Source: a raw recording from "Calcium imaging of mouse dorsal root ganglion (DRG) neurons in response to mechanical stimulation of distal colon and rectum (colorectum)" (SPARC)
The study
The authors image DRGs ex vivo, still connected to the colorectum, to characterise how colorectal sensory neurons respond to mechanical stimuli (distension, mucosal shear) and to chemical stimuli, and where these neurons lie.

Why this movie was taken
It is one of many recordings made to survey ganglia, stimuli and animals; it was not chosen for what it shows. It films the T13 DRG of a male mouse (20.1 weeks, saline group). VGLUT2 sensory neurons express GCaMP6f (brighter when calcium rises); only a small share of a ganglion's neurons serve the colon. The stimulus, read from the file name, is probably graded colorectal distension (15 to 60 mmHg); onset times are not recorded. Widefield. Top panel: fluorescence as deposited, reduced in size. Bottom panel: same field, aligned, each spot's rise over baseline relative to its surroundings (black none, white 4%), lightly smoothed; it hides whole-field changes, and focus shifts, movement, debris or dust can light it up. 173 frames, 0 to 31.0 s, about 0.18 s apart; one frame in 18 was kept, so brief events can be missed. Scale not recorded.

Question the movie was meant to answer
Does any neuron in this ganglion change its calcium signal during the recording and, if so, where and when?

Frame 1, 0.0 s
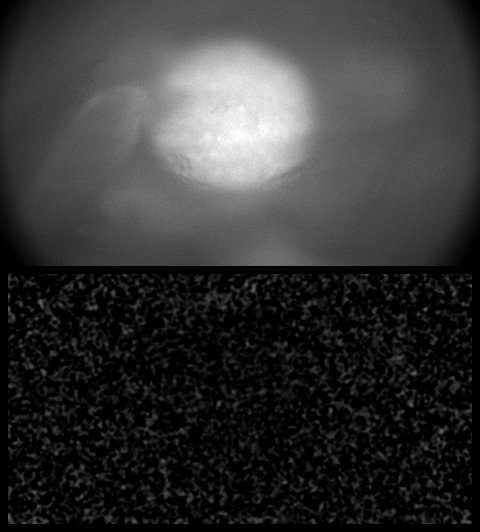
The T13 dorsal root ganglion houses the cell bodies of sensory neurons, each sending one axon branch to the periphery and one to the spinal cord. A few of these neurons supply the colon, which is served by both thoracolumbar (T13-L1) and lumbosacral ganglia (PMC9475039). When the gut wall stretches, mechanically gated channels in their endings depolarise the membrane and spikes run toward the cord. Spikes that also invade the soma open voltage-gated calcium channels there, and GCaMP6f brightens. In L6 ganglia prepared this way, single spikes stay separate in the signal up to about 4 Hz and faster firing sums (PMC6513768), so a lone spike should fade within a fraction of a second. Distension, probably graded here, therefore tests which somata receive colonic input; higher pressures should recruit higher-threshold afferents.

At the start the ganglion appears to be at rest. It forms the rounded, bright body, its glow pooled from resting GCaMP6f in many overlapping VGLUT2 neurons plus tissue autofluorescence, so single somata are barely resolved. The dimmer, curved band beside it is probably nerve root or connective tissue. The rise-over-baseline map holds mainly fine speckle, no stronger inside the ganglion than outside, which is what camera noise would give. No neuron is detectably active, although deep cells or single spikes could go unseen in widefield.

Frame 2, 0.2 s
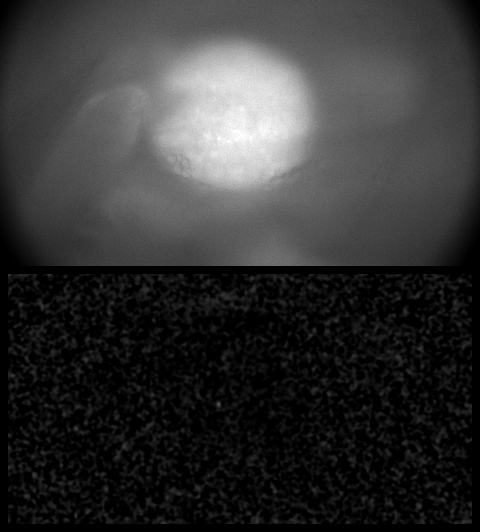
The ganglion still appears to be at rest, with no neuron showing a convincing calcium rise over this fifth of a second. The one candidate is a pinpoint in the lower central part of the ganglion, among the brightest fine grains, which stands slightly above the speckle in the rise-over-baseline map. It was already the ganglion's strongest point at 0.0 s, half hidden by stronger speckle, so the movie does not catch its onset. A soma still clearing calcium from earlier spikes could look like this, and so could a tiny displacement of a bright grain. If a neuron is responding, the spot should either fade smoothly in place or flare again.

The speckle is dimmer inside and outside the ganglion alike, so this says nothing about neuronal activity. If distension has already begun, it has not yet produced a detectable somatic response here.

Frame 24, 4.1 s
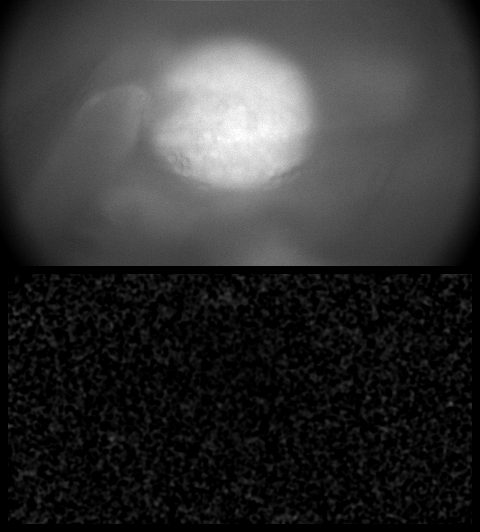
The ganglion remains mostly quiet, and no neuron has mounted a clear calcium response in the first four seconds. The candidate among the bright grains of the lower centre persists and weakens slowly until about 3.2 s, and a second pinpoint beside it is brightest from 1.8 to 2.2 s, so what looks smeared is two adjacent points. Neither flares sharply.

A soma clearing calcium after a few spikes should fade faster than three seconds. Slow, uneven change at two of the ganglion's sharpest grains fits slight tissue movement better, so I would not count either as a response.

One other cell may have fired: a compact spot just above the ganglion's centre appears at 2.7 s and fades within about half a second, rising under 1%. A single spike in one soma could do this, and a spot flashes at the same place in a mucosal-shear recording of this ganglion. However, the ganglion also begins to shift very slightly from about 2.2 s, so it is only possible.

That shift might be the colon beginning to pull on the preparation; if so, most colonic afferents in focus are still below threshold.

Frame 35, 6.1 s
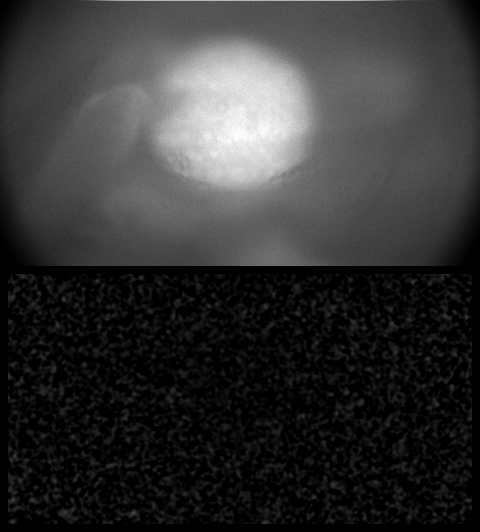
The ganglion stays quiet from 4.1 to 6.1 s, with no neuron showing a detectable somatic calcium rise. The rise-over-baseline map holds only speckle that rearranges from frame to frame, and no soma-sized spot stays in place as GCaMP6f would while a neuron clears calcium over a second or so. The earlier candidate among the bright grains of the lower centre does not return, which further weakens the case for a repeatedly firing neuron there.

The speckle is fainter over the ganglion than around it. That fits photon noise being a smaller fraction of the bright resting glow and does not indicate suppressed neurons, but a weak response in one soma could still be diluted by glow from cells above and below it.

If the colon is already being distended, any colonic afferents here are either below threshold or firing too little, or too deep, to be seen.

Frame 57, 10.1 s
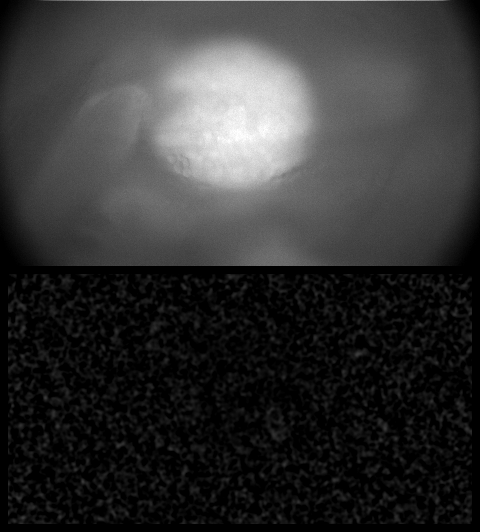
One sensory neuron in the ganglion has probably begun to respond. A faint patch, broader than a sharply focused soma and so plausibly a cell above or below the focal plane, appears in the ganglion's lower right part at about 6.5 s. It stays in place, clearest from 6.8 to 8.1 s, then weaker but detectable at 10.1 s. Its rise is well under 1%, as expected if out-of-focus light and glow from overlapping cells dilute one soma's GCaMP6f signal.

Lasting over three seconds, it far outlives a single spike's transient, so repeated firing would explain it better. A colonic afferent crossing its pressure threshold is one possible cause: a similar patch appears here at about 8 s in a distension recording from another depth, but not in a mucosal-shear recording. Without onset times, spontaneous firing stays open.

The ganglion shifts very slightly at about 8 s, after the patch is established, so that movement does not explain its onset. It may add to the late, ring-like look, which could also be dust on the optics. A pair of pinpoints near the earlier candidate reappears from about 6.5 to 8.3 s, on bright grains where slight movement would mimic activity; I still would not count them.

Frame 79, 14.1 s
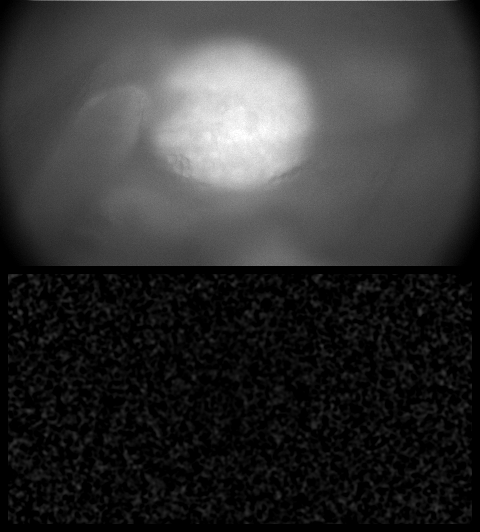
A second neuron, at the ganglion's lower margin just left of its midline, probably fires briefly in this interval. A compact spot appears there at 10.6 s, rises about 1.7% by 10.8 s, dims in place at 11.0 s and is gone by 11.2 s. One or a few spikes would raise and clear somatic GCaMP6f this fast, and the ganglion was not moving as it rose.

The lower right neuron meanwhile quiets: its broad patch sinks toward the speckle from about 11 s, as if its firing slowed.

A third neuron probably fires in the ganglion's upper centre. Its compact spot is faint from 12.1 s, strongest at 12.6 to 12.8 s, nearly 2% above baseline, still visible at 13.2 s and gone by 13.3 s. It stays in place for a second while the ganglion holds still, which argues against both a passing particle and movement. In a distension recording at another depth, a strongly active soma lies at the same place, so this may be that cell seen out of focus.

No neuron in view shows a large, sustained rise. A few spikes per cell would fit afferents near threshold, but could equally be spontaneous.

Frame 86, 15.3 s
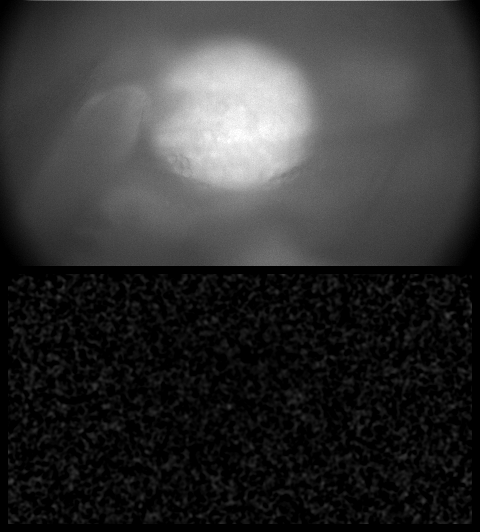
The ganglion stays close to rest from 14.1 to 15.3 s, and no neuron shows a clear calcium transient. Neither the lower-margin neuron nor the upper centre one fires again, so whatever drove their brief spikes is not driving them continuously.

At most, a faint, soma-sized cluster of slightly brighter speckle recurs on the ganglion's right side, just below mid-height, in most of these frames. Slow calcium build-up in a weakly firing neuron, diluted by glow from its neighbours, could look like this. However, the cluster barely exceeds the speckle, does not grow steadily, and its centre wanders, whereas a soma should brighten in place. Slight tissue movement is at least as likely, so I would not count it unless it strengthens. One of the lower central pinpoints is also faintly back at 15.3 s, still without a sharp rise.

If distension is under way, no colonic afferent here is firing strongly enough to be detected.

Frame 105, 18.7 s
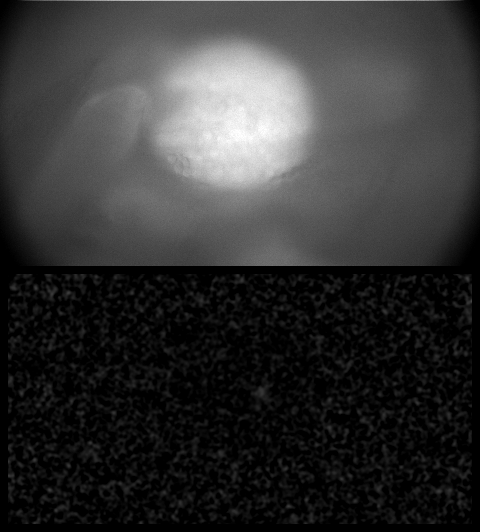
A patch appears just right of the ganglion's centre, slightly below mid-height, but slight tissue movement may explain it as well as a neuron. It is compact with a diffuse edge, plausibly one soma, faint at 18.6 s and above the speckle at 18.7 s, having been absent at 18.2 s. A burst of spikes invading the soma could open its calcium channels and raise GCaMP6f this quickly, and the small rise, under 1%, would fit dilution by glow from overlapping cells. However, it lies on the bright grains of the ganglion's middle, and the ganglion itself starts a small shift at the same moment. A smooth fade that does not follow the tissue back would favour a neuron.

Until then the ganglion was quiet. The weak right-side cluster recurs faintly at 17.7 s but is lost by 18.2 s, so it still does not count; the new patch is nearer the centre and is not that cluster growing. Whether distension drives it cannot be told without onset times.

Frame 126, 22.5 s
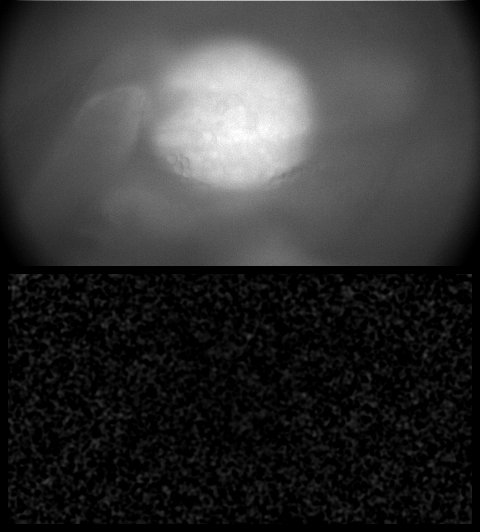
The ganglion gives no convincing response from 18.7 to 22.5 s. The patch just right of its centre peaks at 18.9 s and is lost by 19.3 s, and the ganglion shifts slightly and returns over the same second, so movement of its bright grains explains the patch at least as well as a spike burst. A very faint patch returns at about the same place at 20.5 s without such a shift, then is lost again by 21.3 s. One soma firing two brief bursts could do this, but the return barely exceeds the speckle. I would keep it as possible only.

A faint spot at 19.5 s lies clearly below the upper centre neuron, nearer the ganglion's middle, so it is not that cell firing again. A pinpoint near the upper edge at 22.3 to 22.5 s is no stronger than chance speckle.

If the colon is being held distended, no afferent visible here is sustaining its firing strongly enough to detect.

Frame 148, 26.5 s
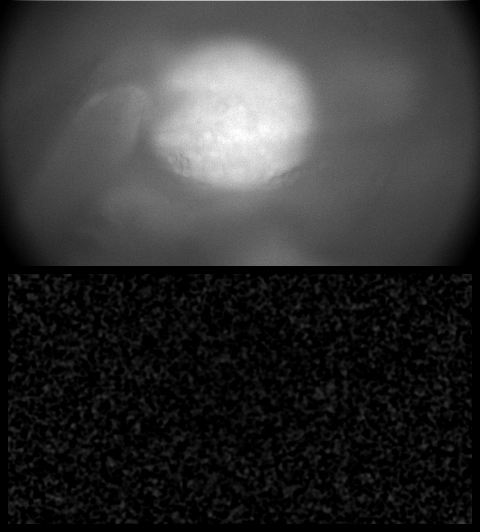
The lower-margin neuron fires again, which makes it probably a real responder. A compact spot returns at exactly its place at 24.0 s, about 1.8% above baseline, dims by 24.3 s and is lost by 24.5 s. Its size and duration match the flash at 10.8 s, as expected if the same small number of spikes invades the same soma, and the ganglion is not shifting as it fires. Thirteen quiet seconds separate the two, so this cell fires rarely here, whatever the distension pressure.

At the right margin, slightly below mid-height, a small spot with a fainter patch beside it lights from 25.6 to 26.0 s, strongest at 25.8 s. Both points stay in place while they brighten and dim, so a drifting particle is unlikely; a brief burst in one elongated or two adjacent out-of-focus neurons is possible. The rise is under 1%, and a fainter patch farther out at 26.5 s is no more than speckle.

The patch just right of the ganglion's centre does not return, which weakens the case for a neuron there.

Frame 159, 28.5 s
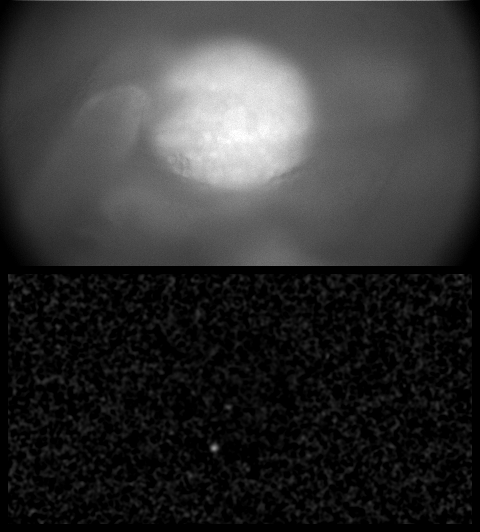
The lower-margin neuron fires a third time, now more strongly, which makes it very probably a real responder. Its spot is absent at 27.4 s, back by 27.6 s at about 1.5 to 2% over baseline, holds there until 28.3 s, then jumps to about 3.5% at 28.5 s. The first step matches its single flashes at 10.8 and 24.0 s. The second is about twice that size, as expected when several spikes arrive faster than the soma can clear calcium. It stays compact and in place, and a cell near the ganglion's edge would be less diluted by glow from neighbours.

A colonic afferent driven above threshold fits, but spontaneous firing does too. The ganglion also begins a slow, slight slide at about 27.6 s. Movement alone would not produce steps at one point, but it could light the fainter spot that appears near the earlier candidate among the lower central bright grains, so I would not count that one.

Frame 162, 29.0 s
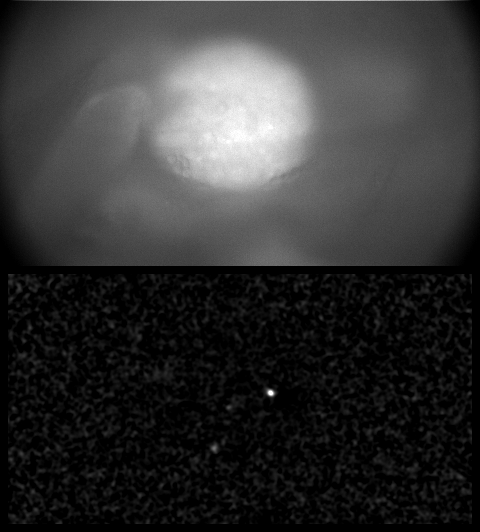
A sensory neuron in the right half of the ganglion, slightly below mid-height, very probably fires here, giving the clearest response so far. It is silent at 28.5 s, barely above baseline at 28.7 s, and about 5% brighter in the raw fluorescence by 28.8 s, where it holds at 29.0 s. Its spot brightens in place, and a matching bright point now stands out among the ganglion's grains. A burst of spikes opening calcium channels in the soma would raise GCaMP6f this fast. The ganglion is sliding slowly throughout, but that drift is gradual and shared, and cannot give an abrupt rise in one soma-sized spot.

The lower-margin neuron peaks at 28.5 to 28.7 s and is already dimming in place, as expected if its firing has slowed and calcium is being cleared. The spot on the lower central grains stays faint and uncertain.

Two cells becoming strongly active within about a second could be colonic afferents recruited by a rising pressure. However, the lower-margin cell had also fired on its own earlier, so without onset times this is a guess.

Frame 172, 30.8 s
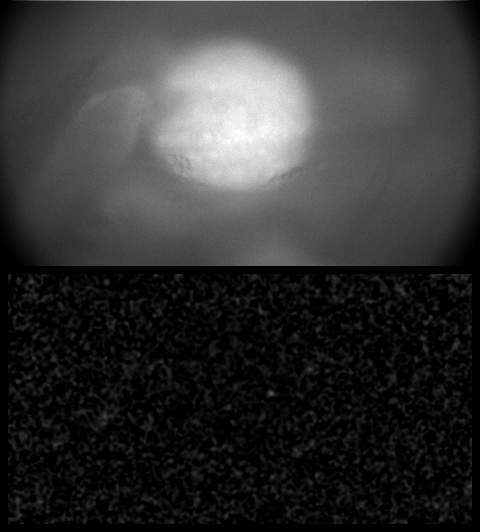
The right-half neuron has stopped firing, or nearly so, and is clearing its calcium, completing the recording's most convincing response. Its raw fluorescence rises within about 0.2 s and then holds near 5 to 5.5% from 28.8 to 29.7 s. A lone spike's signal would already be fading by then, so the soma probably received repeated spikes for most of that second. The signal then halves in about 0.6 s and keeps falling in place to under 2% at 30.8 s, as pumps and buffers lower somatic calcium and GCaMP6f releases it.

The lower-margin neuron fades to near the speckle by about 29.9 s, with only a weak residue after that. Its earlier peak argues against one shift of the tissue lighting both. The lower central spot outlasts it, still faintly present after 29.6 s, while the ganglion keeps its slightly displaced position, so movement fits that spot better.

The right-half cell fires for about a second and then stops. A rapidly adapting colonic afferent, a brief stimulus or a spontaneous burst could all explain this; without onset times, distension cannot be confirmed as the cause.

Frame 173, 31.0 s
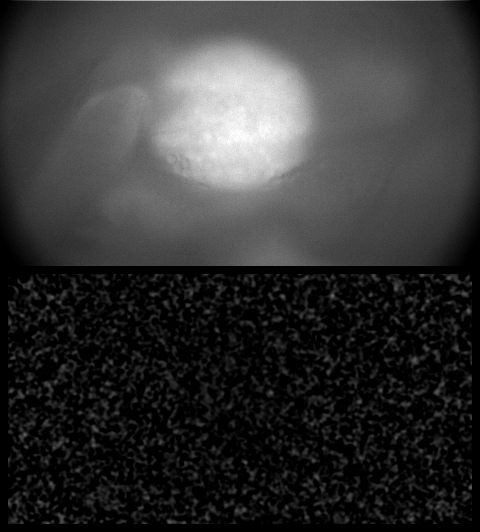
The right-half neuron has cleared most of its calcium but is not quite back at rest. Its spot, still distinct at 30.8 s, remains in the same place at 31.0 s, at roughly a quarter of its peak rise, among speckle that is itself stronger across the field in this frame. Pumps and buffers have probably lowered somatic calcium without a second burst, so the recording ends within the decay. No other neuron brightens convincingly.

The ganglion therefore shows one very probable single burst, in the right half from about 28.8 s, and one very probable repeat responder at the lower margin, which fired at about 10.8, 24.0 and 27.6 to 28.7 s. The lower right patch (6.5 to about 11 s) and the upper centre flash (12.1 to 13.2 s) are probable; the remaining candidates are unproven. Stronger firing late in the recording could fit afferents driven by a rising pressure, but that is a guess, since the lower-margin cell also fired earlier. Stimulus timing, or repeated responses to distension, would be needed to separate this from spontaneous firing.

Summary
The T13 ganglion houses sensory somata, a few of which serve the colon. Spikes from stretched endings invade the soma and open calcium channels, so GCaMP6f brightens quickly, then fades as calcium is cleared. In L6 ganglia prepared this way, single spikes stay separate up to about 4 Hz and faster firing sums (PMC6513768).

Here most neurons stayed near rest. A neuron at the lower margin very probably fired repeatedly: two brief flashes of under 2% at 10.6 to 11.0 s and 23.8 to 24.3 s, then a stepwise response from 27.6 s that peaked at about 3.5% at 28.5 to 28.7 s and faded by about 29.9 s. A second neuron, in the right half slightly below mid-height, very probably fired a burst: its raw fluorescence jumped about 5% between 28.7 and 28.8 s, held until about 29.7 s, halved in about 0.6 s and was at roughly a quarter of its peak at 31.0 s. A broad patch in the lower right (6.5 to about 11 s) and a compact flash in the upper centre (12.1 to 13.2 s) are probably out-of-focus neurons. Spots just above centre (2.7 s), just right of centre (18.6 to 19.1 s) and at the right margin (25.6 to 26.0 s) are only possible, and the 18.6 s patch coincided with a small tissue shift. Pinpoints on the lower central grains fit movement better.

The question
Yes: two neurons very probably changed their calcium signal, the lower-margin cell at about 10.8, 24.0 and 27.6 to 29.9 s, and the right-half cell from 28.8 s to the end. Return to the same place at similar size supports the first; an abrupt rise and in-place decay in the raw fluorescence supports the second. Two more, lower right and upper centre, probably did.

The movie answers where and when for the main responders, but the answer is partial. Deep, weak or very brief responses could be missed. Without onset times, the movie cannot show that distension caused any event.

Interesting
1. The lower-margin cell's three onsets begin with steps of similar size (1.5 to 2%), and the late response then doubles. Each step may be one or a few spikes, with faster firing summing at the end. Confidence in the repeats is high; the spike count is a guess. The full-rate recording, or recording spikes from the same soma, would test it.

2. The right-half cell's signal held near its peak for about 0.9 s before decaying, longer than one spike should last, so it probably fired a train and then stopped. Adaptation, a brief stimulus or a spontaneous burst could end it. Confidence in the plateau is high; its cause is a guess. Holding distension steady would separate these.

3. The lower right patch also appears at the same place, from about 8 s, in a distension recording at another depth of this ganglion, but not in a mucosal-shear recording. It could be a distension-sensitive cell lying out of focus; dust is less likely but not excluded. Confidence is moderate. Focusing on that depth with logged pressure would test it.

4. The ganglion shifts slightly from about 2 s, in a pattern that resembles two other distension recordings and is much smaller in a shear recording. Distension may tug on the preparation, which would give an indirect hint of stimulus timing. Confidence is low to moderate. A pressure trace would settle it.

